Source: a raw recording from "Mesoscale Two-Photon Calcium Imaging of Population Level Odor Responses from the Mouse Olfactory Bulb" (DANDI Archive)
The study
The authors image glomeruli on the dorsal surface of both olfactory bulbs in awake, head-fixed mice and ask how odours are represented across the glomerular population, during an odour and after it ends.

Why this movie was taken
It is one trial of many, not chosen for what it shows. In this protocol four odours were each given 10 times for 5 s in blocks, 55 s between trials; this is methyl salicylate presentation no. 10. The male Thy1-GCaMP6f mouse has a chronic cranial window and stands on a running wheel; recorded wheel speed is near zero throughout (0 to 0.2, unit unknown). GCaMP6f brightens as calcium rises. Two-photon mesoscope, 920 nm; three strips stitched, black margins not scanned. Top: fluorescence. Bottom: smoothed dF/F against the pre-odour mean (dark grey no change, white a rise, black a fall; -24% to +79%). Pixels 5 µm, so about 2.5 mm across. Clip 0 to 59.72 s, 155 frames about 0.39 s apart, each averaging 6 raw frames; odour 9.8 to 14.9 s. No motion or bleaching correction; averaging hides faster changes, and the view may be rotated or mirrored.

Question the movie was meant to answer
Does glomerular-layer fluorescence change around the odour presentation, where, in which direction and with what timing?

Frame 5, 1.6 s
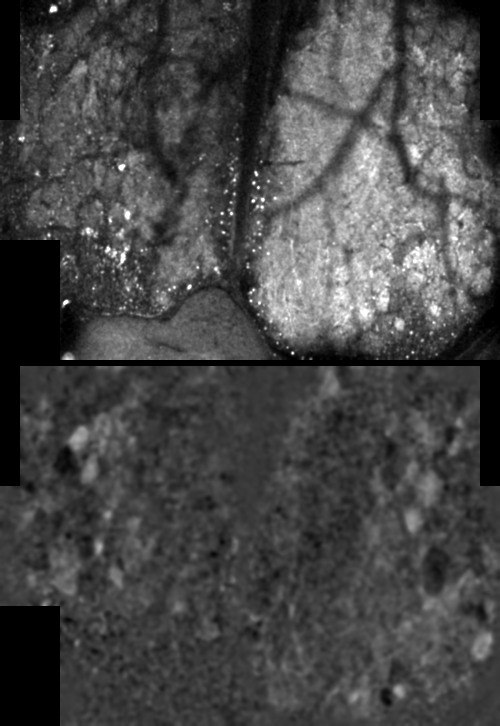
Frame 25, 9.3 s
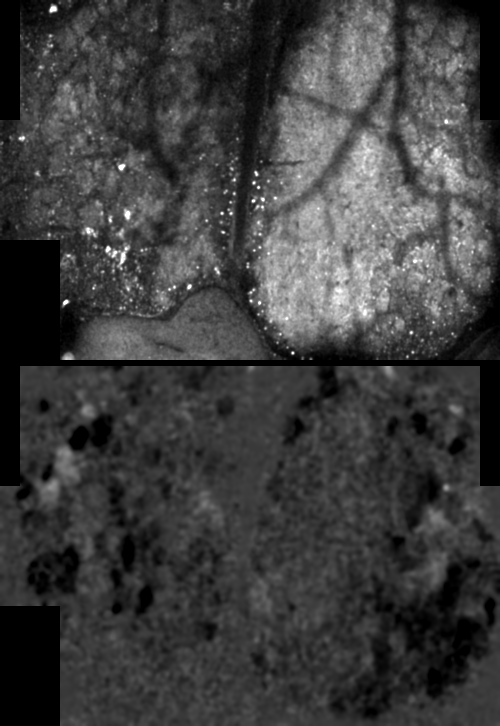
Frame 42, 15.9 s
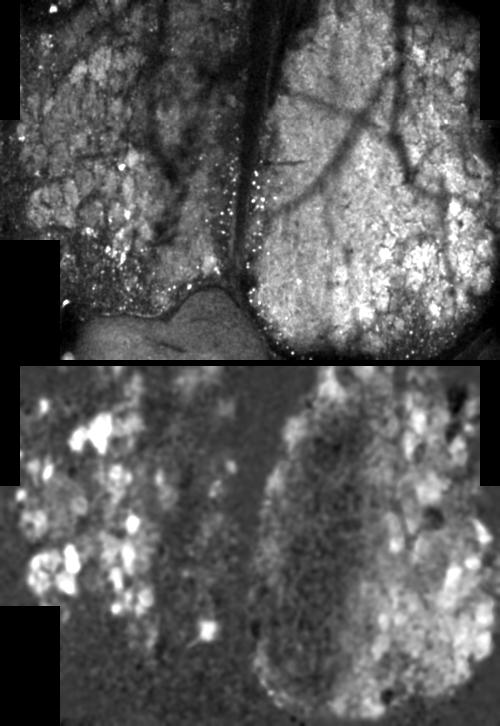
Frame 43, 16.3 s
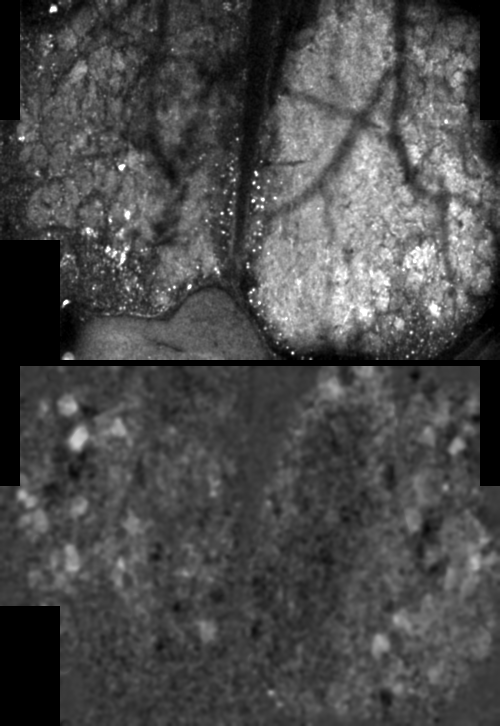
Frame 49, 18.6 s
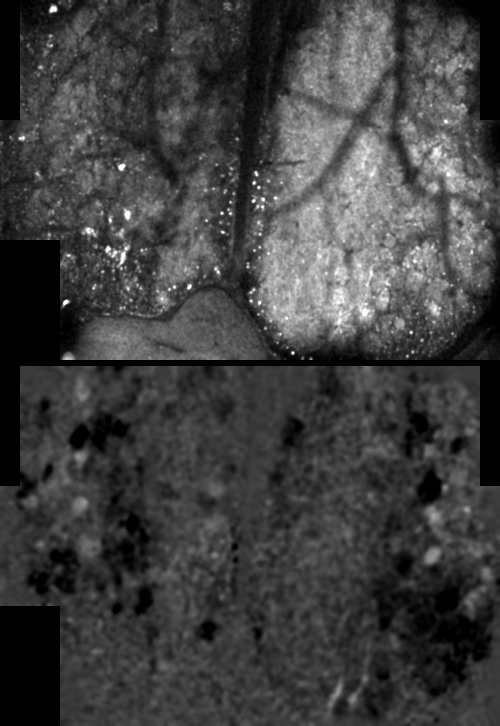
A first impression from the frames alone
The 'late-firing' posterior glomerulus may be antiphase rather than simply delayed. The notes describe this site as lighting up as bursts end (19.8, 23.7, 53.9 to 54.3 s). The frames also show it, or an immediate neighbour, dark in or just after bursts at 1.6, 3.1, 15.9, 37.2 and 41.9 s, and bright in troughs at 31.4 and 57.8 s, when no burst had just ended. Fixed delayed input would not predict firing in the middle of a trough; release from inhibition by active neighbours would, as would independent input. At 23.7 s a bright spot and a dark spot lie side by side, so two glomeruli of opposite behaviour may be mixed.

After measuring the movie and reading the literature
Antiphase spot is two neighbours, one lagging
In this one-minute recording, a spot in a mouse's smell centre that seemed to fire out of step is really two patches about 70 µm apart: one kept brightening after the shared burst had peaked in 11 of 13 bursts, and the other joined only some bursts and also fired between them.

Not available: respiration, raw 15 Hz frames, other trials of this pair, anatomy, or any manipulation. The mechanism is therefore untested.

Thy1-GCaMP6f in the glomerular layer reports mainly mitral and tufted cell tufts, so a compact patch is probably one glomerulus's output. Most glomeruli here brighten together in brief bursts. The first reader saw a posterior spot that lit as bursts ended, was dark in others and lit in troughs, and proposed antiphase behaviour or a mixed pair.

It is a pair 70 µm apart, D and N, with image shift at most 0.15 px. Late flashes are mainly N; dark frames and the 57.8 s trough flash are D. D's darkness is mostly a baseline effect: its own early events raised the pre-odour mean, and the five dark frames lie at percentiles 19 to 57 of its trace.

N trails the population. It is brighter one frame (0.39 s) after the burst peak in 11 of 13 bursts, by more than 0.1 in 8; none of 106 active control sites, and one of 144 distant sites, does so. The lag is present before the odour and in both later thirds. A pure shift explains 63% of N's variance and a slow rise without shift 64%, so late onset is not shown. N also responds to the odour (+0.45).

D is weakly coupled, best r 0.19, but not independent: it is raised at the peak of 7 of 13 bursts, and 8 of its 14 events are near bursts (4.5 expected). That is opposite to antiphase. Burst-locked suppression and rebound were both absent, in tests that catch effects of 0.2 every time and 0.1 in 81% and 72% of simulations. Against this, D is slightly low at +3 to +6 frames, and D-N residual r is -0.17, shrinking to between -0.05 and -0.11 with lagged regression. That last test reliably finds only strong inhibition (0.5 N, 87%), so weak inhibition of D by N remains possible.

I conclude: one late or slow glomerulus beside one weakly coupled glomerulus, cause untested. Two other sessions were opened, but the pair could not be matched, so the claim covers one pair in one minute.

The source-paper passages read do not address this. Nearest is PMC3610170, with shared fluctuations across glomeruli in awake mice; glomerulus-specific latency (PMC6397951) and basal activity (PMC13116878) are also known. This is a modest new example.

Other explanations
1. D released from inhibition by active neighbours (reader's reading). FOR: D at +3 to +6 frames -0.12 against -0.05 (fraction 0.04, uncorrected; this is low, so it argues for late suppression, not rebound). AGAINST: no suppression at 0 to +1 frames (+0.023; 5% bound -0.117) and no rebound at +2 to +4 (-0.088; 95% bound +0.025). With injected effects of 0.2 dF/F both tests detect 100%, of 0.1 they detect 81% and 72%, of 0.05 only 45% and 26%. Neighbours (n=13 sites) are not quiet before D events, 0.022 against null 0.007. About 10%.
2. N directly inhibits D. FOR: zero-lag-regressed r -0.17, shift fraction 0.058. AGAINST: after lagged regression -0.11 over the clip (critical -0.17) and -0.05 after 16 s; similar values occur in 5% of 75 neighbour pairs and 16% of far pairs. The test detects injected inhibition of 0.5 N in 87% of runs, 0.3 N in 62%, 0.2 N in 40%, so weak inhibition is not excluded. About 15%.
3. N has a slow rise, not a delayed onset. Unresolved: for t>16 s pure shift (0.5 s) explains 63% of N, slow rise without shift 64%, shift plus slow decay 67%. About 50%.
4. One compartmented glomerulus: separate patches, opposite at 57.8 s; about 5%.
5. Lateral motion artefact: about 1%; axial motion not measurable directly.
6. Special caudal (necklace) type: position only, untested; about 5%.

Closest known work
Nearest: PMC3610170 (opened, passages): awake mitral/tufted imaging, fluctuations shared across glomeruli, each sniff producing a small response in all glomeruli. Same: shared bursts plus glomerulus-specific signal. Left as new: only this example of one late or slow and one weakly coupled glomerulus side by side; no such pair was seen in the passages read.
PMC6397951 (opened, passages): onset latency depends on the glomerulus, spread about 150 ms. Same: glomerulus-specific timing. Differs: juxtaglomerular cells, odour-evoked; N trails by about 0.4 s at 0.39 s sampling.
PMC13116878 (opened, passages): stable glomerulus-specific basal activity in awake mice. Differs: mean level, not timing.
PMC6597857 (opened, passages): diverse inhalation-linked latency, time to peak and duration in mitral and tufted cells; artificial inhalation with odorant.
PMC5130179 (opened, passages): interglomerular and necklace connectivity in slices; background only.
PMC8059884 (abstract only): diverse dynamics of glutamate drive onto mitral/tufted dendrites.

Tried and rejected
Antiphase: rejected for N (best r +0.70) and unsupported for D (best r +0.19, raised at burst peaks). Burst-locked release in D: no effect, with good power at 0.1 to 0.2 dF/F. N-D inhibition: not detected, but power is good only from about 0.5 N. Delayed onset as a proven mechanism for N: withdrawn, since slow rise fits equally well. Partners: N's a check value of 0.70 fell to 0.43 to 0.47 with lagged regression, borderline; D had one site marginally above null after 16 s (0.55 at x=281, y=244, null maximum 0.51) but not over the full clip (0.38, null maximum 0.44). Motion: rejected. Cross-session matching: not secure. A check failed on syntax and was rerun as a check.
PROJECTION, AVERAGING, EXCERPTING: averaging six raw frames cannot by itself make one patch trail 106 others treated alike, but it can turn a shorter delay or slow rise into a one-frame shift. Stitching should add under one raw frame, about 65 ms (inference from the 15.5 Hz rate). Single-plane imaging could mix in fluorescence from just above or below. The clip is 930 of 167,000 raw frames, so stability over the session is unknown.

